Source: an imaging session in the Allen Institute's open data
# In a running mouse, a small shift of the eye changes which cortical cells answer a picture

One neuron in this mouse's primary visual cortex answered a particular photograph on 67 of 72 flashes. On another 226 flashes of the same photograph, it answered twice. The mouse was running in both cases. The first kind of flash was commoner early in the hour, but the contrast held throughout. What separated them was the position of the eye, which differed by less than a tenth of the pupil's width.

The case matters because this mouse's eye usually moved when it started or stopped running, and crept slowly as the hour passed. Some of what looks like noise, an effect of running or a drifting code therefore probably began with where the picture fell on the retina. The same patch of cortex held a second surprise. When a picture vanished, a different pattern of cells reported which one it had been, and the most dependable of those responses leaned heavily on running.

## The circuit and the experiment

Excitatory cells in layer 2/3 of primary visual cortex combine input from layer 4 and the thalamus with input from their neighbours, and pass the result to higher visual areas. Each responds to a limited region of the retina, its receptive field. Local inhibitory cells keep their firing sparse and help adjust it to the animal's state.

Here 130 excitatory cells, 175 micrometres deep, were imaged 31 times a second in a seven-month-old female mouse. They carried the calcium indicator GCaMP6f. An "event" below is an abrupt rise in a cell's fluorescence, probably a short burst of spikes. Many single spikes will have gone unseen.

The mouse had been trained to lick when a repeating picture changed. On this day the spout was withdrawn and it only watched. The eight photographs were fairly new to it: they were not its training set, and it had met them in three earlier sessions. Each flash lasted a quarter of a second and was followed by half a second of grey. Over one hour the picture changed 351 times and 214 flashes were skipped. Five minutes of grey screen came before and after, and ten showings of a 30-second film ended the session.

Passive viewing did not mean rest. The head-fixed mouse ran for 85% of the picture hour, typically at 49 cm/s, and covered about 1.4 km. It did not slow down when the picture changed. All measurements below come from this one session.

## A flash strongly recruits one or two cells in 130

The median cell produced 0.7 events a minute during the pictures, and the busiest tenth of the cells produced 43% of all events. A typical event raised fluorescence by 28%, one in a hundred exceeded about 170%, and isolated events decayed by half in about 0.2 seconds.

While a picture was on the screen, an average of 1.4 cells began an event. On 30% of flashes none did. Yet 87 cells distinguished among the pictures more than shuffling would allow, and the median one gave 70% of its events to a single favourite. These cells were choosy but seldom dependable. The median one answered its favourite on only 3.5% of flashes, and just two answered on more than half, both at 82%. Even so, the events from one flash identified the picture 66% of the time on held-out trials, where guessing gives 12.5%.

Weaker activity was more widespread: averaged over flashes, each picture measurably brightened 4 to 16 cells. Inhibition probably holds most cells below the threshold for a burst, so that only a close match to the receptive field gets through. Such a cell should be sensitive to small changes in its input.

To follow individual cells, the sections below use the 50 most dependable responses, each a pairing of one cell with one picture that it answered on at least 5% of flashes. Of these, 32 came during the picture and 18 only in the grey gap after it.

## Eye position helps decide who answers

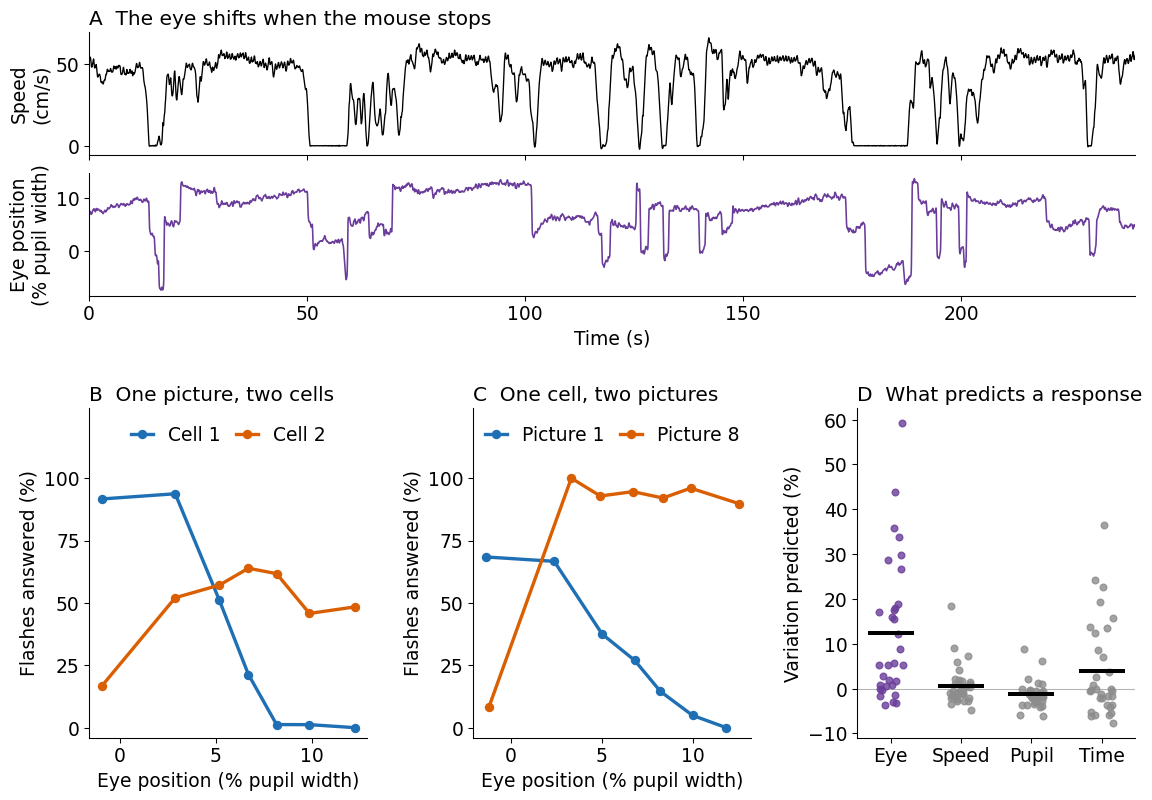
*A: four minutes of running speed and horizontal eye position, with zero at the eye's usual resting place. B to D: running periods only. In D each dot is one of the 32 picture responses, tested on held-out trials, and bars are means.*

When the mouse ran, the eye typically sat about 8% of a pupil width to the side of its resting place. That is probably a few degrees of visual angle, although the camera was not calibrated. The eye also jumped and drifted within runs, which allows its position to be separated from running itself.

During running, 20 of the 32 picture responses depended on eye position after allowing for speed, pupil size, brain motion, repetition and time in the session. Eye position alone predicted an average of 12% of the flash-to-flash variation in response size, with a median of 6% and a maximum of 59%. Speed predicted under 1% on average, fluctuations of the pupil nothing, and elapsed time 4%. Most variation remained unexplained, but the eye was the best of these predictors.

Cells did not all move together. The neuron described at the start, cell 1 in the figure, fell from 93% of flashes to 1% as the eye left its resting place. Another cell with the same favourite picture rose from 17% to about half. One neuron even changed its favourite. With the eye near rest it answered one picture on 13 of 19 flashes and a second on 1 of 12. With the eye well to the side, it answered the first on 10% of flashes and the second on 93%. Neither a general change in excitability nor a cell slipping out of focus would reverse a preference.

The effect was also immediate. On 152 occasions the eye shifted between two consecutive flashes of the same picture while the mouse ran. In 112 of them, the cells' responses changed in the direction predicted from other trials.

Across the population, the pattern of which cells answered which picture was repeatable when the eye stayed in the same range, with correlations of 0.76 and 0.78 between separate sets of trials. Between the two ends of the eye's range, the correlation fell to 0.38–0.48. A readout that identified about 70% of pictures at one eye position managed 45–55% at the other. The code was substantially rearranged, though part of it survived.

The probable mechanism is simple. Moving the eye slides edges across receptive fields, and a high threshold turns a modest change in input into an all-or-none change in output. Receptive fields were not mapped, so this remains an inference. The changes were also lopsided. About two thirds of the sensitive responses were stronger near the resting position, where twice as many cells answered each flash, 2.1 against 1.0. The eye tended to be there early in a run, when the circuit was most active, and allowing for that, speed and time cut the ratio to 1.7. The remainder might reflect adaptation to the usual view, an unmeasured internal state, or simply where these eight pictures had their edges.

## Slow drift follows the eye only in part

Between the first and last 20 minutes of pictures, comparing running with running, 15 of the 32 picture responses fell by more than half and three more than doubled. Over the same interval the pupil widened by about 18%, which argues against the mouse growing drowsy. Its centre crept a further 4% of a pupil width sideways and 5% vertically, some of which may reflect the widening itself.

A cell's sensitivity to brief eye shifts predicted its fate over the hour, with a rank correlation of 0.58. The opening cell seemed to lose its response, falling from 48% of flashes to 7%. Yet after the first 20 minutes it still answered 20 of the 24 flashes that caught the eye near rest, though by the end at half its early strength. Its preferred view had become rare.

Other work has shown that changes in behaviour can pass for drift in the visual code (Sadeh and Clopath, 2022). Eye position is probably one route, but about two thirds of the fading responses still fell by more than half at matched horizontal positions. One cell produced 84 of its 110 picture-hour events in the first five minutes and then fell almost silent. Habituation to fairly new pictures could do this, but so could a slow change of focus. The imaged field slid by two cell widths over the hour, and cells whose resting glow dimmed tended to lose events, with a rank correlation of about 0.3.

## Different cells name the picture after it has gone

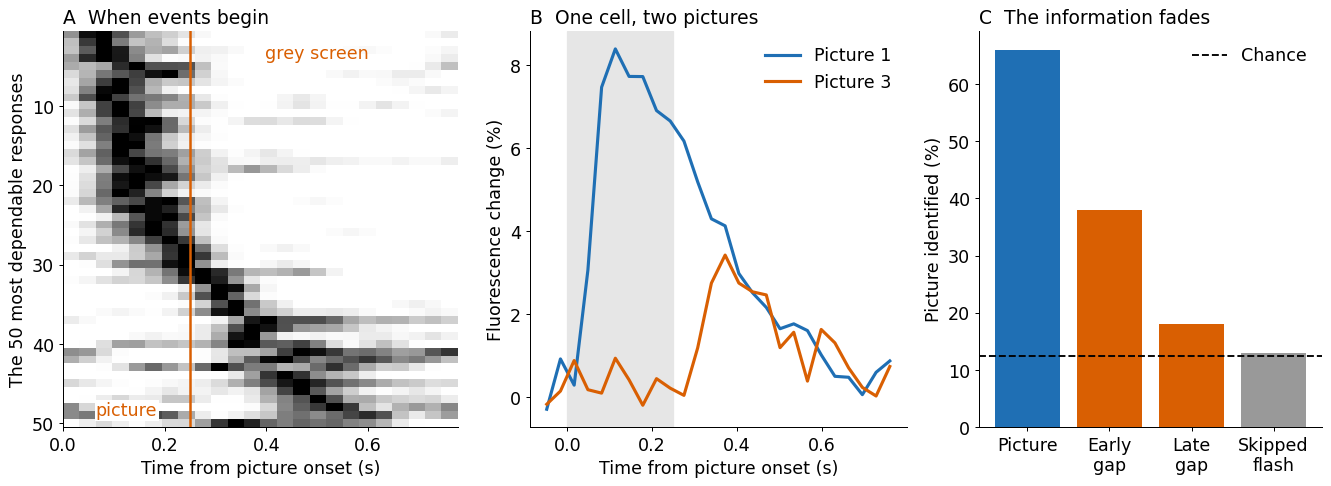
*A: event timing for the 50 responses, each scaled to its own peak, ordered on half of the trials and shown for the other half. B: one cell's average responses, with the flash shaded. C: how often new events identified the current or most recent picture.*

The grey gaps took up two thirds of the time and held 49% of the events, at about 1.5 times the rate on a steady grey screen. These were fresh rises in fluorescence, distinct from the fading glow of earlier ones. Fifty-three cells were selective in the gap for the picture just shown, and 18 of them showed no selectivity while it was visible.

The gap had its own pattern. Which cells followed which picture was repeatable between separate sets of trials, with a correlation of 0.68, but it resembled the pattern during the picture only weakly, at about 0.2. Of 35 cells selective in both periods, 22 had different favourites in the two. The cell in panel B answered the arrival of one picture and the departure of another. Gap events identified the preceding picture 41% of the time, whereas a readout trained on the visible picture scored only 19% on them.

Picture responses typically began about 140 milliseconds after onset. Gap responses were spread out. The sharpest began about 70 milliseconds after the picture disappeared, with the middle half of their events falling within a single imaging frame. Others began 200 to 300 milliseconds after it.

The fast ones are probably ordinary visual responses to the return of grey. Where a picture was dark the screen brightens, and where it was bright the screen dims, so its removal acts like a brief negative image and suits different receptive fields. The slower ones might be rebounds from inhibition, though that is a guess.

This activity makes a poor memory. Identification fell from 38% in the first half of the gap to 18% in the second. When the next flash was skipped it fell to 13%, which is chance. Total fluorescence still gave 24% at the end of a skipped flash, which could reflect lingering calcium or spiking too weak to count as events. Nor did the population signal the missing flash: its rate sank to 0.6 events per cell per minute, close to the 0.8 seen on a steady grey screen.

## Repetition weakens some cells and builds up at least one

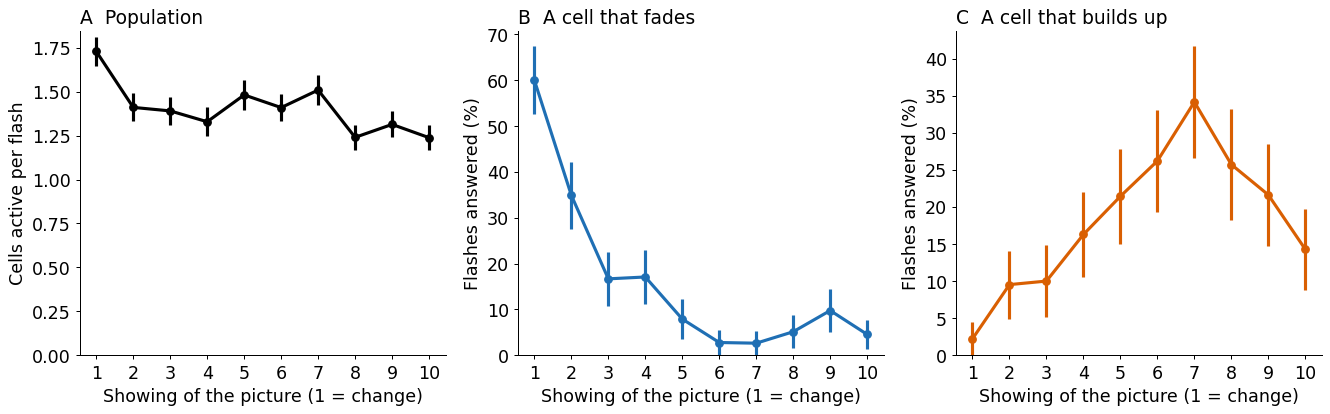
*Responses during the picture over successive showings after a change, with standard errors. B and C show two extreme cells, each with its preferred picture.*

A changed picture recruited 1.34 times as many cells as one shown five or more times (95% interval 1.21–1.45), with no reward on offer. Most of that advantage was gone by the second showing. Gap activity was also higher after a change, by a factor of 1.20.

The modest average hid large differences. Ten of the 50 dependable responses shrank significantly with repetition, and two, both in one cell, clearly grew. One fading cell came close to being a change detector for a single picture, answering 60% of first showings, 35% of second showings and 5% from the fifth onward. The growing cell did the reverse, answering 2% of first showings and 25% from the fifth onward. It built up for both of the pictures it liked, even after allowing for eye position and speed.

Depression of recently used synapses is a likely cause of the fading, and models suggest that it can supply the short memory this task needs (Hu and colleagues, 2021). Build-up requires something more, such as inhibition that tires faster than excitation. Other experiments in mouse visual cortex have tied depressing and sensitizing responses to the balance of input from parvalbumin and somatostatin interneurons (Heintz and colleagues, 2022). Those cells were not recorded here.

## Starting to run excites the circuit more than running does

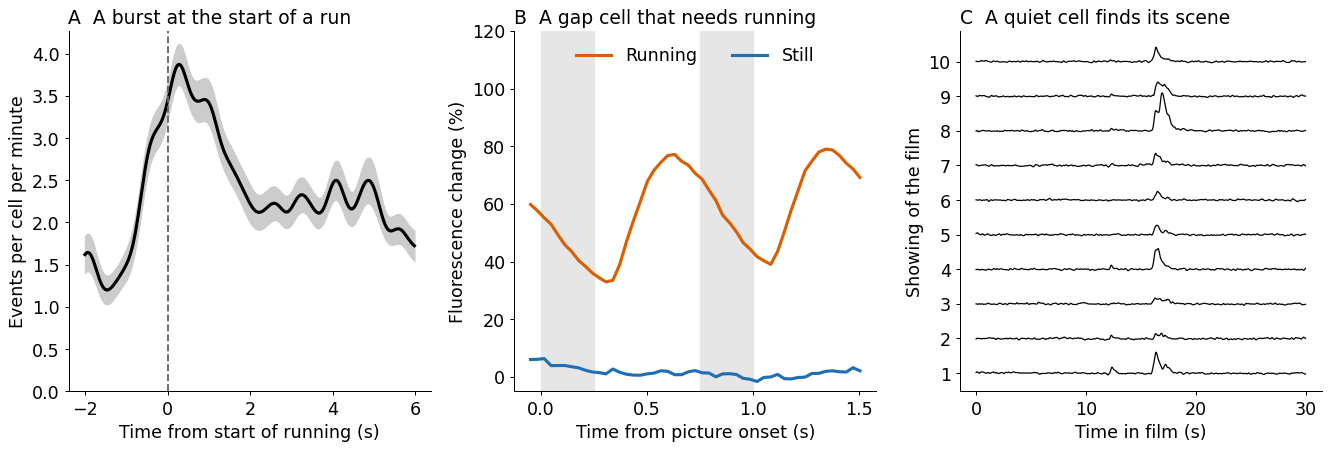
*A: population activity around 55 starts, with standard error. B: the most active cell during its preferred picture, with flashes shaded. C: a different cell's fluorescence during the ten showings of the film.*

Running is widely reported to amplify responses in this area. Here the increase in overall activity was brief. At the start of a run, the rate rose from 1.4 to 3.5 events per cell per minute, beginning about half a second before the wheel got going. More than 15 seconds into a run it was 1.2, no higher than the 1.5 of a mouse standing still. The eye's shift may hide a modest lasting gain: at matched eye positions, flashes recruited roughly a third more cells in long runs than at rest.

A burst also accompanied 15 starts on the plain grey screen, 2.6 against a background of 0.8, so it did not need a picture sliding across the retina. Arousal or motor-related input is the probable source. Eye jumps may add to it, since they accompanied four starts in five and briefly doubled the rate even in mid-run.

The steady total concealed an exchange of cells. Of the 32 picture responses, 15 were at least twice as large during running and five at rest. That imbalance arose because the mouse mostly ran: responses picked from equal numbers of running and resting flashes split evenly. Sensitivity to eye position, measured within running alone, predicted which way a response went, with a rank correlation of 0.56. Part of the apparent effect of running is therefore probably an effect of looking elsewhere.

Gap responses behaved differently. Few depended detectably on eye position, but 13 of the 18 were at least twice as large during running. This preference survived equal sampling, although total gap activity was no higher than at rest. The most active cell in the field fired after its preferred picture on 278 of 422 flashes during running and on none of 94 at rest. Restricting the comparison to overlapping eye positions left 74 of 109 against none of 26. A plausible guess is that running supplies a background drive on which a slow visual after-effect can reach threshold.

## Some quiet cells were waiting for another scene

The film drew almost the same overall activity as the pictures, 1.5 events per cell per minute against 1.6, but from different cells. A cell's rate during the pictures said little about its rate during the film, with a rank correlation of 0.16. The three most dependable picture cells each produced at least 550 events in the picture hour, and between none and six in five minutes of film.

Thirty-two cells fired within the same half-second of the film on at least five of its ten showings, where chance predicts fewer than one. Eighteen of them had produced fewer than 30 events in the whole picture hour. The cell in panel C had produced ten, yet it fired at the same scene on every showing. Another cell, a modest gap responder whose fluorescence at most doubled during the pictures, rose by 220–300% at one moment of the film. Its ten peaks fell within about 140 milliseconds of one another.

About a third of the quiet cells were thus capable of repeatable firing. Cells are picked out largely by their activity, so the share among all quiet neurons may be lower. The film probably reached them because it offers motion and many more patterns than eight photographs can, although it also came last in the session. In this patch of cortex, a cell's silence could mean simply that the right pattern had not yet landed on the right part of the retina.

